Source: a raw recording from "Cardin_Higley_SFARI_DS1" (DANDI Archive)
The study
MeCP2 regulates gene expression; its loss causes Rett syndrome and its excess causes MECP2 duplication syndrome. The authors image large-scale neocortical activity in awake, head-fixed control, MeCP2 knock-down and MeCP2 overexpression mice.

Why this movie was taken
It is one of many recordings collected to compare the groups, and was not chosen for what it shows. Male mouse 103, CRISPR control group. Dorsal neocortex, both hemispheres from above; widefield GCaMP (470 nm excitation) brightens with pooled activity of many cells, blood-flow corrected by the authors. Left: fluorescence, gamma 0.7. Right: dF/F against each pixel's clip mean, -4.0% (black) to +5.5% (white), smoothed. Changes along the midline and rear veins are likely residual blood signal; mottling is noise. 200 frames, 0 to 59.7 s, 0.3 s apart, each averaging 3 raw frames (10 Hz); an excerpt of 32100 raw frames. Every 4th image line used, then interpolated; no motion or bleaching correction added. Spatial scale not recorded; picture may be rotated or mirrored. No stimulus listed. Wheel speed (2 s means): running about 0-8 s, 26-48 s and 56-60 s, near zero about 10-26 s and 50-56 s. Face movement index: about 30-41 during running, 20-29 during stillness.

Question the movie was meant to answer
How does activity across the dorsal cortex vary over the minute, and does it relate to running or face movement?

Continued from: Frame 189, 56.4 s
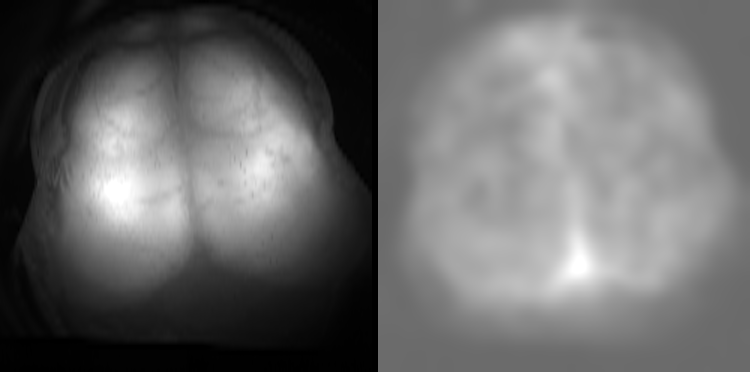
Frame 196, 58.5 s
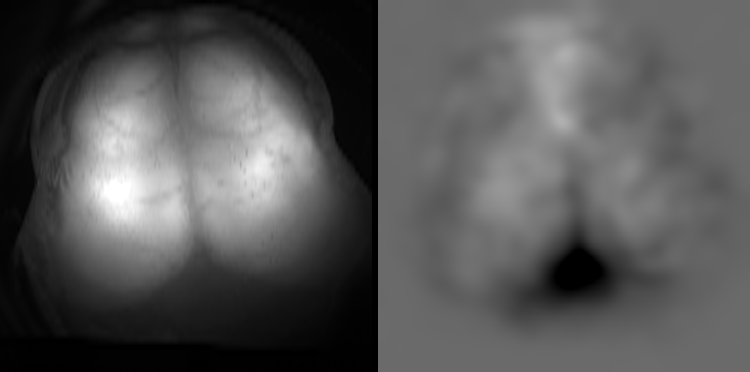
The cortex answers running onset with another burst rather than a plateau, and it peaks within a second. Both hemispheres climb to roughly 3-4% above their clip means by 56.7 s, and central patches, probably limb somatosensory or parietal cortex, now stand out on both sides, more strongly in one hemisphere at 57.0 s. The limb-related component missing at 56.4 s therefore follows almost at once, as at 27.3 s, fitting an arousal surge joined by stepping-related input. By 57.6 s lateral frontal cortex has fallen back while posterior and medial cortex stay raised. Most cortex nears its mean by 58.2 s, and at 58.5 s only a faint central advantage remains, with the lateral margins low although running continues.

The rear veins again go from saturated to far below their mean while cortex is still high, so venous signal cannot explain the whole burst. This repeated order suggests a consistent venous pressure or volume response to running onset, which may inflate the peak and exaggerate the decline.

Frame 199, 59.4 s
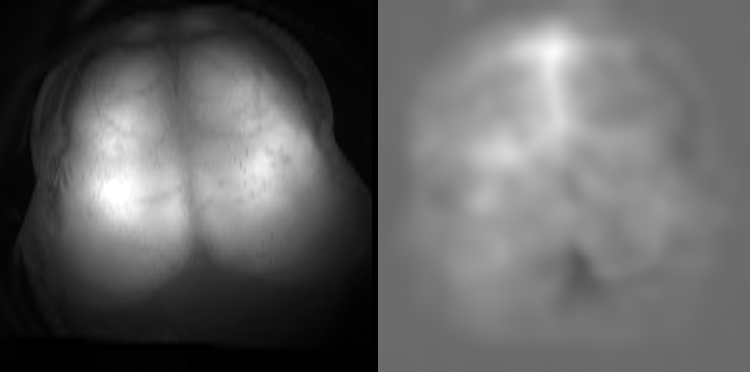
The running cortex rises again about a second after its onset burst has faded, this time unevenly. At 58.8 s most territory has slipped to or slightly below its clip mean, lowest in lateral frontal cortex, and at 59.1 s it is still close to its mean. By 59.4 s both hemispheres stand about 1% above their means, while a frontal-central patch, probably forelimb or whisker sensorimotor cortex, rises clearly higher in one hemisphere, with a smaller spot behind it. A modest shared arousal fluctuation plus an uneven step, whisk or postural adjustment could produce this, as I suggested for the one-sided activation at 47.4 s.

The rear veins swing from low to high by 59.1 s while cortex barely changes, then dip as cortex rises, so they do not explain the rise. The frontal midline brightens sharply, however, and probably inflates neighbouring medial cortex. Running onset thus again gives a burst followed by fluctuation, but with only two onsets the coupling remains suggestive.

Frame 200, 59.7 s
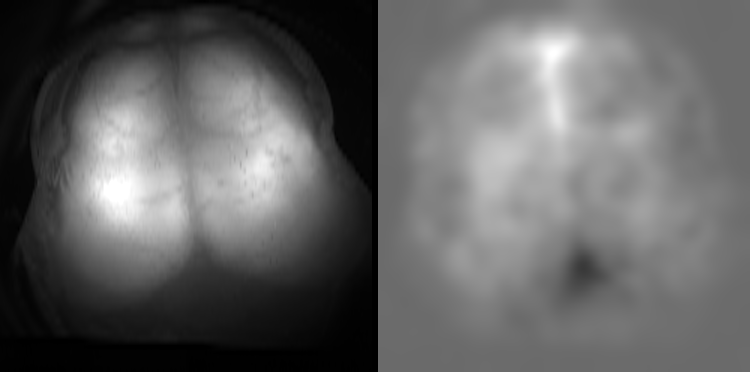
The running cortex holds its modest rise of about 1% through the last frame, while the one-sided sensorimotor activation becomes less focal. The frontal-central patch that stood out at 59.4 s weakens at its peak and merges with the territory behind it into a broader central band, probably limb or whisker somatosensory cortex. A smaller spot appears at a roughly matching place in the other hemisphere. Calcium clearing at the first site while input continues to neighbouring areas, with callosal or alternating limb drive to the other side, could produce this, but the 0.3 s change is small and the new spot is near the mottling. The rear veins darken further without pulling central cortex down, while the frontal midline stays high, probably from residual blood signal.

Over the minute, running onset twice brought a broad burst. Paired central cortex lay below its mean in nearly every still moment and above it in nearly every running one, though depth and height swung by a few percent within each state. Locomotion therefore goes with a clear shift in cortical level, largest in limb territory, on which faster fluctuations ride. Face movement rose and fell with running, so its separate contribution remains unresolved.

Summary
The dorsal cortex of this awake control mouse combines sensory, motor and neuromodulatory drive, and GCaMP reports the pooled calcium activity of its neurons. Both hemispheres mostly rose and fell together, as expected from shared input and callosal links. During the first run, activity fluctuated, with paired central patches, probably limb somatosensory or parietal cortex. Both hemispheres fell at 8.4-9.0 s as running ended, and the low was deepest at 12.0-12.3 s, most of all in central cortex. Stillness brought broad dips and recoveries every second or two, deep again at 21.9 s. As running resumed, cortex jumped about 3% at 27.0 s, became centred on the paired patches, surged again at 29.7 s and faded by 31.2 s. Later running included a shallow low (37.8 s), a broad rise (42.9 s) and a sensorimotor band that began in one hemisphere (47.1-47.7 s). Central lows returned at 49.2-54.3 s. A posterolateral burst at 54.9 s ended by 55.5 s, before another broad burst at 56.4-57.6 s and a modest, uneven rise at 59.4-59.7 s.

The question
Activity varied as broad, mostly two-sided swings of a few percent, with regional patterns on top, and it was related to running. In 2 s means, cortical level followed wheel speed (r about 0.8). Central cortex averaged about 1.5% above its mean in running and 2% below in stillness. Both running onsets coincided with broad bursts (27.0, 56.4 s). Within a state the link broke down: level did not grow with speed during running, cortex swung during stillness, and posterior cortex activated near zero wheel speed (54.9 s). Face movement tracked cortex equally well (r about 0.8), but it also tracked running (r about 0.9), so this minute cannot separate them. Residual blood signal limits confidence, because the frontal midline followed speed even more closely. The vessels hardly moved, so sideways brain movement explains little over the cortex itself. There were only two onsets, and wheel averaging hides their exact order.

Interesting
1. Posterolateral cortex, probably visual and association areas, activated on both sides at 54.9 s, and more weakly at 25.5 s near running onset and at 16.8-17.1 s in stillness. Rises of about 1% also occur in another recording of this mouse with no running. A spontaneous event is therefore at least as likely as preparation, though the 54.9 s burst is larger than the others. Neuronal origin is fairly likely. Align many such events to unaveraged wheel, pupil and face traces, in darkness and light.

2. Onset bursts began broadly, then gained paired central peaks within about 0.3-0.6 s (27.0-27.6 s, 56.4-57.0 s). Global arousal drive may be joined by limb input. Confidence is moderate, as blood signal may inflate the first step; GFP that ignores calcium also brightens about 1% at running onset (PMC12119086). Test with paw tracking, a calcium-insensitive reporter, and cholinergic or noradrenergic blockade.

3. Rear veins went from saturated to far below their mean within about a second after both onsets, while cortex was still high. In other mice, large draining veins lose haemoglobin early in locomotion and regain it later (PMC11931294), which would brighten and then darken them. The sequence is clear here, but in another control mouse the rear veins stayed bright through a run, so it is not universal. Test with the haemodynamic reference channel and vessel-diameter imaging.

